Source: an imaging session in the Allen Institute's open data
# VGLUT3-lineage cells in motor cortex switch on together, and one follows three seconds later

In this patch of mouse motor cortex, about half of the recorded cells switch on together roughly five times a minute and stay on for a few seconds. They do so whether or not there is a task. When one of them was put in control of a water spout, nearly every reward came during these shared bouts.

Two cells stood out. One gave its main response about three seconds after a bout began, even when the bout went on much longer. The other was the cell that controlled the spout. Late in the session its response to the bouts fell by more than half while its neighbours carried on, and the mouse began to fail.

## The cells and the task

The cells were labelled through Slc17a8, the gene for the vesicular glutamate transporter VGLUT3. From other work, VGLUT3 in cortex and hippocampus is best known as a marker of certain cholecystokinin (CCK) basket cells. These inhibitory neurons contact the cell bodies of pyramidal neurons and can release glutamate along with GABA (Pelkey and colleagues, eLife, 2020). The label used here is permanent, however, so it can also mark cells that used the gene only during development. Nothing in this session establishes the type of any individual cell.

The experimenter chose 43 cells about 150 µm deep, in upper layer 2/3 of primary motor cortex, in a head-fixed male mouse aged three and a half months. Their calcium signals were imaged 58 times a second, for 104 seconds of rest and then 15.5 minutes of task. Activity is given as the percentage rise in a cell's brightness above its baseline.

Each trial began with a tone. The brightness of one cell, the conditioned cell, then set the speed at which a spout travelled 7 mm towards the mouth. Arrival within ten seconds was a hit, and a lick then released water. After a hit, the next trial waited until the conditioned cell was briefly quiet. The mouse scored 43 hits in 78 trials and collected 42 rewards. The experimenter twice lowered the gain, meaning the spout speed earned by a given brightness: to 45% of its starting value at trial 14, and to 38% at trial 52. In earlier work with this task, mice raised the conditioned cell's activity within tens of trials while most neighbours changed little (Daie and colleagues, bioRxiv, 2026). This mouse's training history is unknown.

## The population has one dominant state

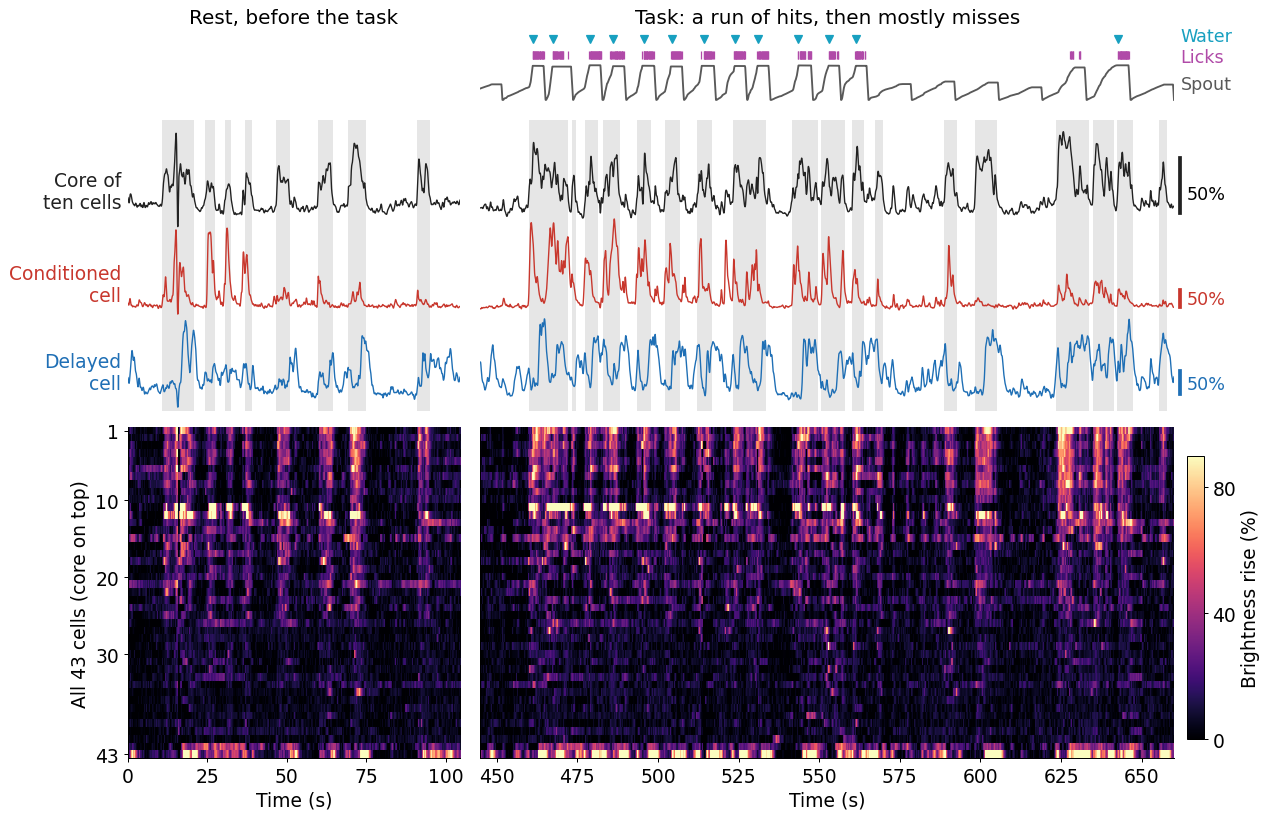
Ten cells form a tightly coupled core, whose bouts of activity are shaded grey above. A typical pair of core cells correlated at 0.70. The core produced 77 bouts during the task, with a median length of 4.1 seconds, and these filled 44% of the time. The gaps between them could last more than half a minute. Core cells were 15 to 38 percentage points brighter in bouts than between them. In all, 24 of the 43 cells rose by at least 10 points. None fell on average, although background light could hide a small fall.

The task did not create this organisation. At rest the core produced eight bouts, also with a median length of 4.1 seconds, and its pairs correlated at 0.68. Across all 43 cells, the pairs that were most coupled at rest were also most coupled in the task (correlation 0.84).

Nor are bouts simply responses to water. Of the 42 rewards, 39 arrived during a bout that had already been running for a median of 2.1 seconds. Water was followed by only a modest further rise in the core, from 28% to 35%. And more than half of the bouts contained no water at all.

Stray light from surrounding tissue is unlikely to explain the core, because the 15 least responsive cells rose by only about 2 to 6 points. The brain did shift by about 2 µm in depth during bouts, but depth, measured once a second, accounted for only 17% of the core's variance. Core cells had independent frame-to-frame noise, so they are not one cell counted repeatedly.

The probable cause is a common input tied to movement or arousal. The small brain shift suggests that the mouse was moving, although neither its body nor its pupil could be examined. In visual cortex, CCK-type interneurons of the Sncg class and most VIP interneurons become more active during running (Bugeon and colleagues, Nature, 2022). If bouts do mark movement, the core fits that pattern and differs from hippocampal CCK basket cells, which are quiet during locomotion and active at rest (Dudok and colleagues, Neuron, 2021).

## One cell answers three seconds late

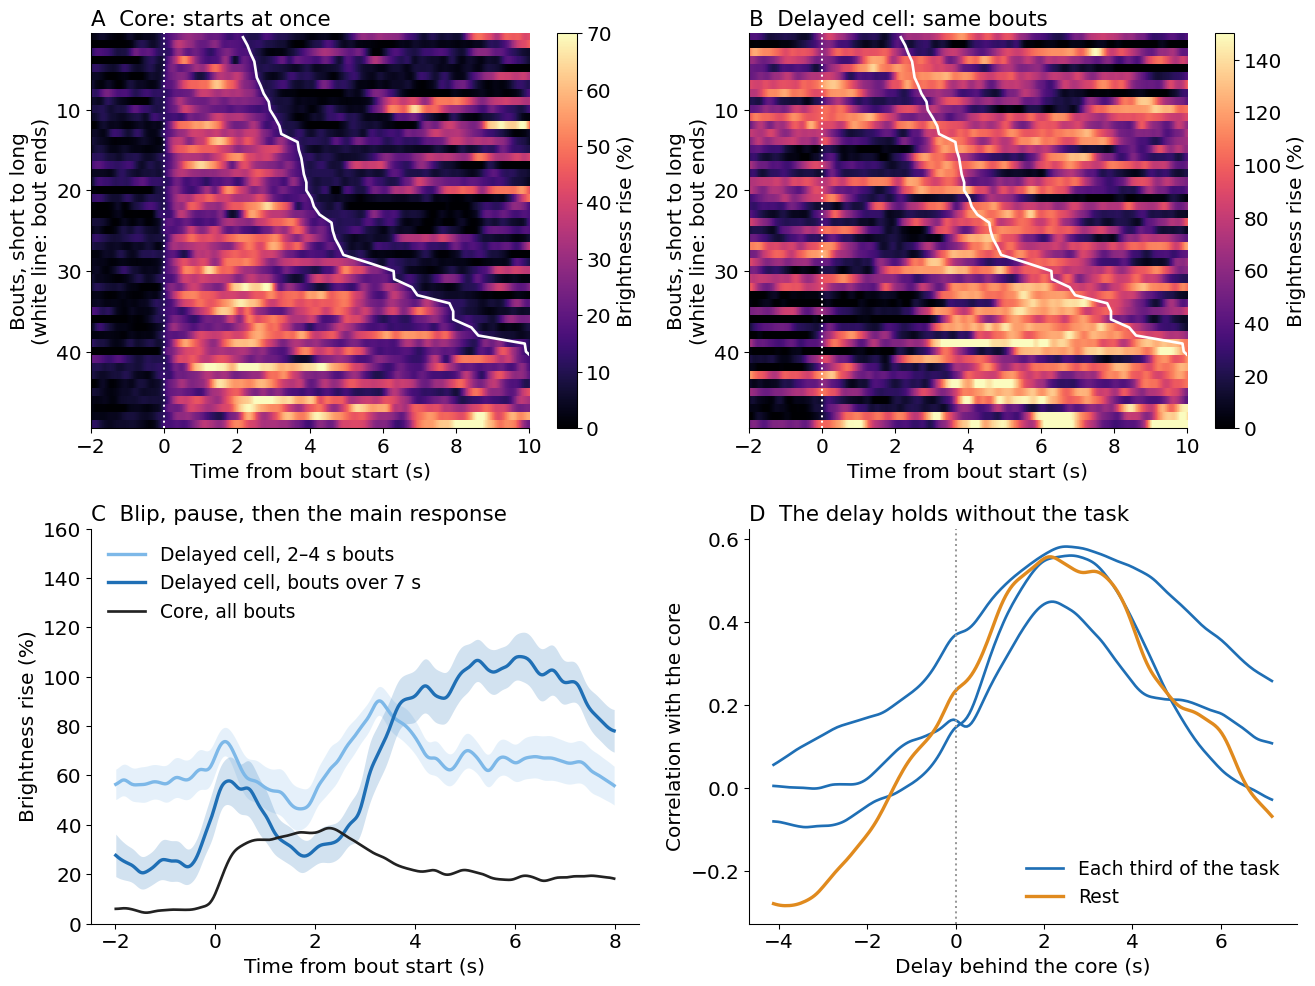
Thirty-eight of the 43 cells followed the core most closely at a lag of about a tenth of a second or less. The clearest exception, the delayed cell, responded in three phases. Across 49 well-separated bouts, it first gave a brief blip of about 19 points as the core switched on. It then fell back to about its earlier level, reaching 38% at 1.8 seconds although the core was fully active. Finally it climbed to 86%, passing halfway at 2.9 seconds (95% interval 2.6 to 3.2). The late rise appeared in 39 of the 49 bouts, and on single bouts it mostly came between two and five seconds.

The cell does not wait for the bout to end. In short bouts, typically 3 seconds long, it rose at 2.5 seconds. In long bouts, typically 10 seconds long, it rose at 3.2 seconds and stayed active alongside the core. Seven extra seconds of bout postponed it by less than one.

It does, however, tend to rise just as the core eases from its peak. Across the delayed cell's steepest climb, the core fell on average from 37% to 25%, twice the fall expected at that stage of a bout (p < 0.001). Even in long bouts the core stepped down at that moment, from 50% to 35%.

The delay does not depend on drinking. It was 2.9 seconds both with and without licking, although the response reached a higher level with licking. Taken over whole stretches of activity, the cell trailed the core by 2.2, 2.6 and 2.5 seconds in the three thirds of the task, and by 2.1 seconds at rest.

This cell's activity therefore reflects the recent past. On held-out stretches of the session, the core's present level predicted 4% of its fluctuations, whereas the core's last eight seconds predicted 37%. Brain depth predicted only 6%. Four other cells also lagged, by 2.5 to 4.4 seconds, and one of them repeated the same three phases at half the size. Motion could contribute to these smaller signals.

The mechanism is a guess. The cell may receive the same excitation as the core, but be inhibited during the most intense part of a bout and released as that eases. It also dipped just after large bursts of the conditioned cell, which fits that idea. But calcium cannot distinguish inhibition from a lapse in excitation, and a slow neuromodulatory drive would give a similar shape. An astrocyte overlapping a neuron could also combine a slow signal with a fast one. If the signal comes from an inhibitory neuron, its targets get a window of about two seconds at the start of each active period before its strongest inhibition arrives.

## The spout rode on the bouts

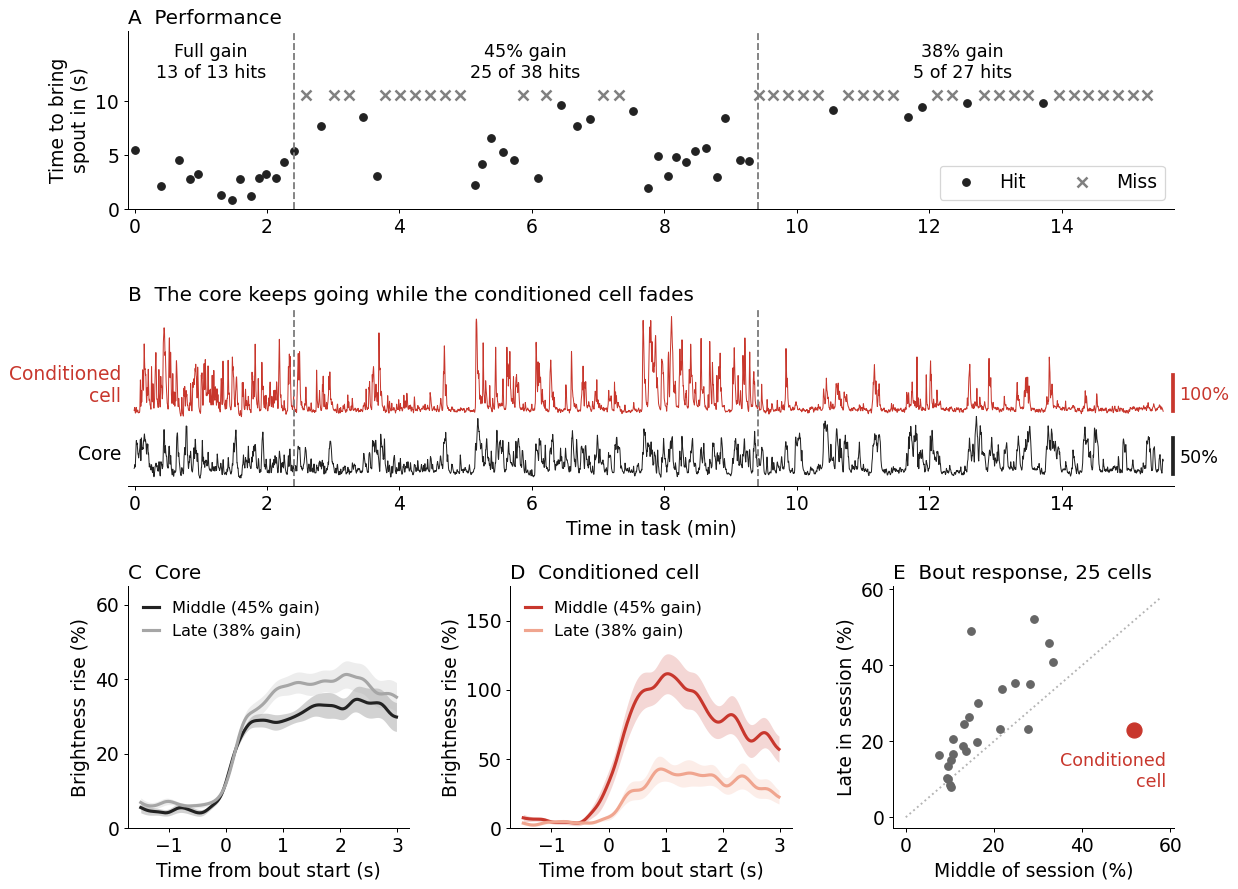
The conditioned cell was a burster. It produced 123 large bursts in the task, the biggest reaching 270%, and 79% of them fell within bouts. After the first cut in gain, 29 of 30 hits were completed during a bout. Bouts filled 36% of the time in which the spout could move, yet supplied 64% of its travel. Because the core excludes the conditioned cell, this link is not built into the task.

The first 13 trials were all hits, but they prove little. At the starting gain, the cell's resting brightness alone would have brought the spout in within about seven seconds. After the first cut, the mouse hit on only 4 of 13 trials. It then recovered to 21 of the next 25, ending with 12 in a row.

The recovery looks like learning, and the conditioned cell was indeed more active then: 44% on average, against 17% in the preceding slump and 23% at rest. But most of that change came from the population spending more time switched on. Bouts filled 22% of the slump and 60% of the recovery, while the cell's level within bouts rose only from 50% to 64%. Extra drinking does not explain this, because bout time also tripled while the spout was still travelling. The cell had averaged 47% in the opening trials, so the recovery set no new high.

Nor was its activity clearly timed to the trials. Replayed through the task's rule, the recovery period yields 22 hits with its true timing and 20 on average when shifted at random against the tones (p = 0.09). The likeliest account is that the mouse entered an existing active state more often, perhaps by moving more, and that this state carried the conditioned cell along. That may be a learned strategy, but it is not evidence of selective control over one neuron.

## Then the conditioned cell weakened

After the second cut in gain, the mouse hit on only 5 of 27 trials, and each hit took more than 8.5 seconds. The cut itself was too small to explain this. The late activity would have earned only 7 hits at the previous gain, whereas the activity of the recovery would have earned 20 of 25 at the lower one.

This failure differed from the earlier slump, because the bouts continued. They filled 43% of the late period, against 45% of the middle period between the two cuts. In the first second of a bout, before any licking, the core reached 26% in the middle period and 30% late. Over the same second, the conditioned cell fell from 83% to 27% (21 and 22 bouts, p < 0.001).

No other responsive cell changed like this. The conditioned cell kept only 44% of its contrast between bouts and gaps, which took it from the strongest responder to an ordinary one. The other 24 clearly responsive cells kept at least 79%, and 21 of them gained.

Fading of the image explains little. The cell's average baseline dimmed by 5% between the two periods, against 4% for the others, and it could still burst to 200%. Part of the field dimmed further in the last two and a half minutes, but the drop was already present before that (83% to 40%, p = 0.02). The mouse also still licked vigorously for all five late rewards. One caution is that the gain was cut just after the best run, so some decline was to be expected.

The cell had in fact done the same thing before the task began. It averaged 84% in the first four bouts at rest and only 25% in the last four, while the core went from 27% to 34%. Such a drop therefore needs neither a cut in gain nor a loss of reward, and it can reverse.

The conditioned cell thus seems to need something beyond the input that drives the core. A plausible guess is that it is tied to a particular movement or effort that accompanies only some bouts, and that the mouse made it less often late in the session. The delayed cell hints at a general drift in state: its activity between bouts fell from 78% in the opening trials to 29% late. Changing excitability of the conditioned cell itself remains possible. Either way, one cell's share in a common state can more than halve within minutes while that state persists.

## Cells keep their places within a bout

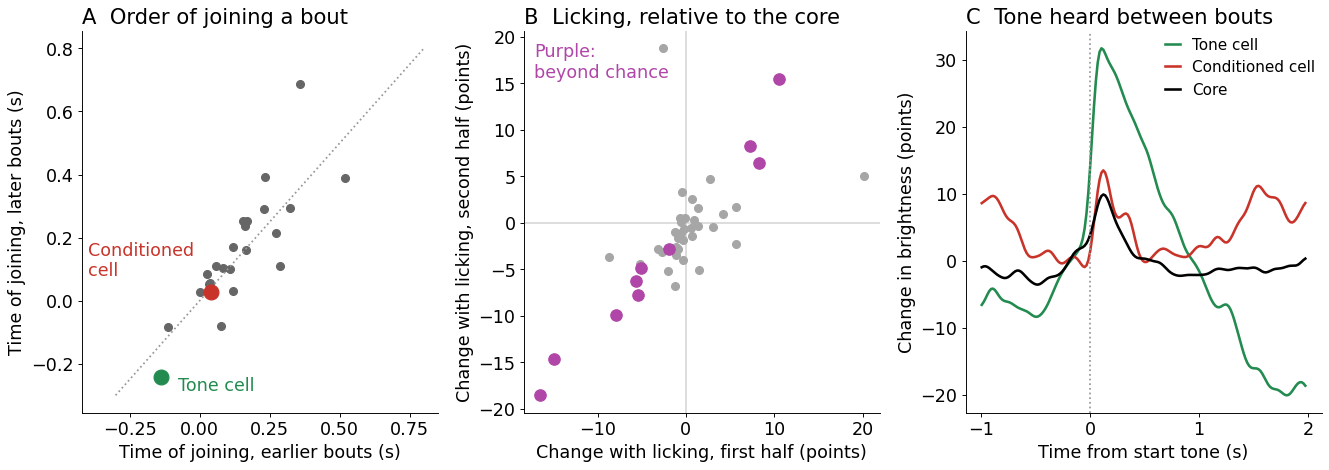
Although the cells rise together, they do not rise at quite the same moment. Among 24 responsive cells, the earliest reached half of its response 0.18 seconds before the core's bout began, and the latest 0.62 seconds after. The order was nearly the same in earlier and later bouts (rank correlation 0.87). Cells probably differ in how much of the shared drive they need before they fire. Differences in calcium handling could also contribute, so the order need not be a chain of connections.

Licking divides the cells further. Compared with other moments of equal core activity and equal time into a bout, ten cells changed beyond chance during licking. Three preferred it, by 7 to 15 points. Seven were less active than expected, and the two most affected fell short by 14 and 19 points. Across all cells, these preferences held between the two halves of the session (correlation 0.70, higher than in any of 100 time-shifted controls).

These preferences are relative to the core, and even the seven remained brighter during licking than between bouts. They may be tuned to other movements that lessen when the mouse drinks. The three that preferred licking each rose by about 15 points when water arrived. In that respect they resemble VIP interneurons, most of which are recruited by reward across the cortex (Szadai and colleagues, eLife, 2022). Licking and water nearly always coincided, so their effects cannot be separated.

## The tone reaches the circuit but rarely starts a bout

Sixteen tones came after a miss while the core was quiet. At least nine of the 43 cells responded reliably to them, including the delayed cell and four core cells. The strongest, the tone cell, responded every time. It peaked at about 30 points within roughly a tenth of a second, then dipped below its earlier level. The tone cell was also the first cell to rise in bouts. The spout finished withdrawing a tenth or two of a second before each tone, so its stopping may contribute to these responses.

The core responded to 14 of the 16 tones, but only with a flicker of about 10 points, gone within half a second. The conditioned cell's response was not reliable. Just one of the tones was followed by a bout within two seconds. About a fifth of comparable quiet moments were, a difference within chance for so few tones.

A fast alerting input thus appears to reach many of these cells without being enough to switch the circuit on. The tone cell's lead in both situations suggests that it is especially sensitive to such input. Its tone response did not wane as performance failed: over all trials, it was about twice as large in the second half of the session as in the first.

## A sparse minority fires in brief events

Nine weakly coupled cells had a different style. They were almost always near baseline, and produced isolated events at a median rate of 0.9 a minute. A typical event reached about 50% and lasted about half a second at half height. Together they produced 146 such events, against only five downward deflections of similar size, so few are noise. These cells spent at most 3% of the time more than 30% above baseline. Core cells spent 8 to 33% of the time there.

Even the sparse cells felt the shared state. Bouts held 73% of their events in 44% of the time, which makes an event about three and a half times as likely inside a bout as outside. Yet a typical sparse cell skipped most bouts. They probably receive the common drive but sit far enough below threshold that they need additional input to burst. Their brief, rare events resemble those of pyramidal neurons, while the core's sustained activity resembles that of interneurons, so the label may cover more than one class. That is an inference from signal shape alone.

## What this adds up to

In this one session, VGLUT3-lineage cells of upper motor cortex mainly shared a slow alternation between active and quiet states that existed before the task began. On top of it, individual cells kept stable timings and preferences, including one delay of about three seconds. The mouse succeeded when bouts were frequent and the conditioned cell responded strongly in them, and it failed once for lack of each. The cells were hand-picked, so their proportions are not a census, and the movement or arousal signal that probably drives them was not measured.

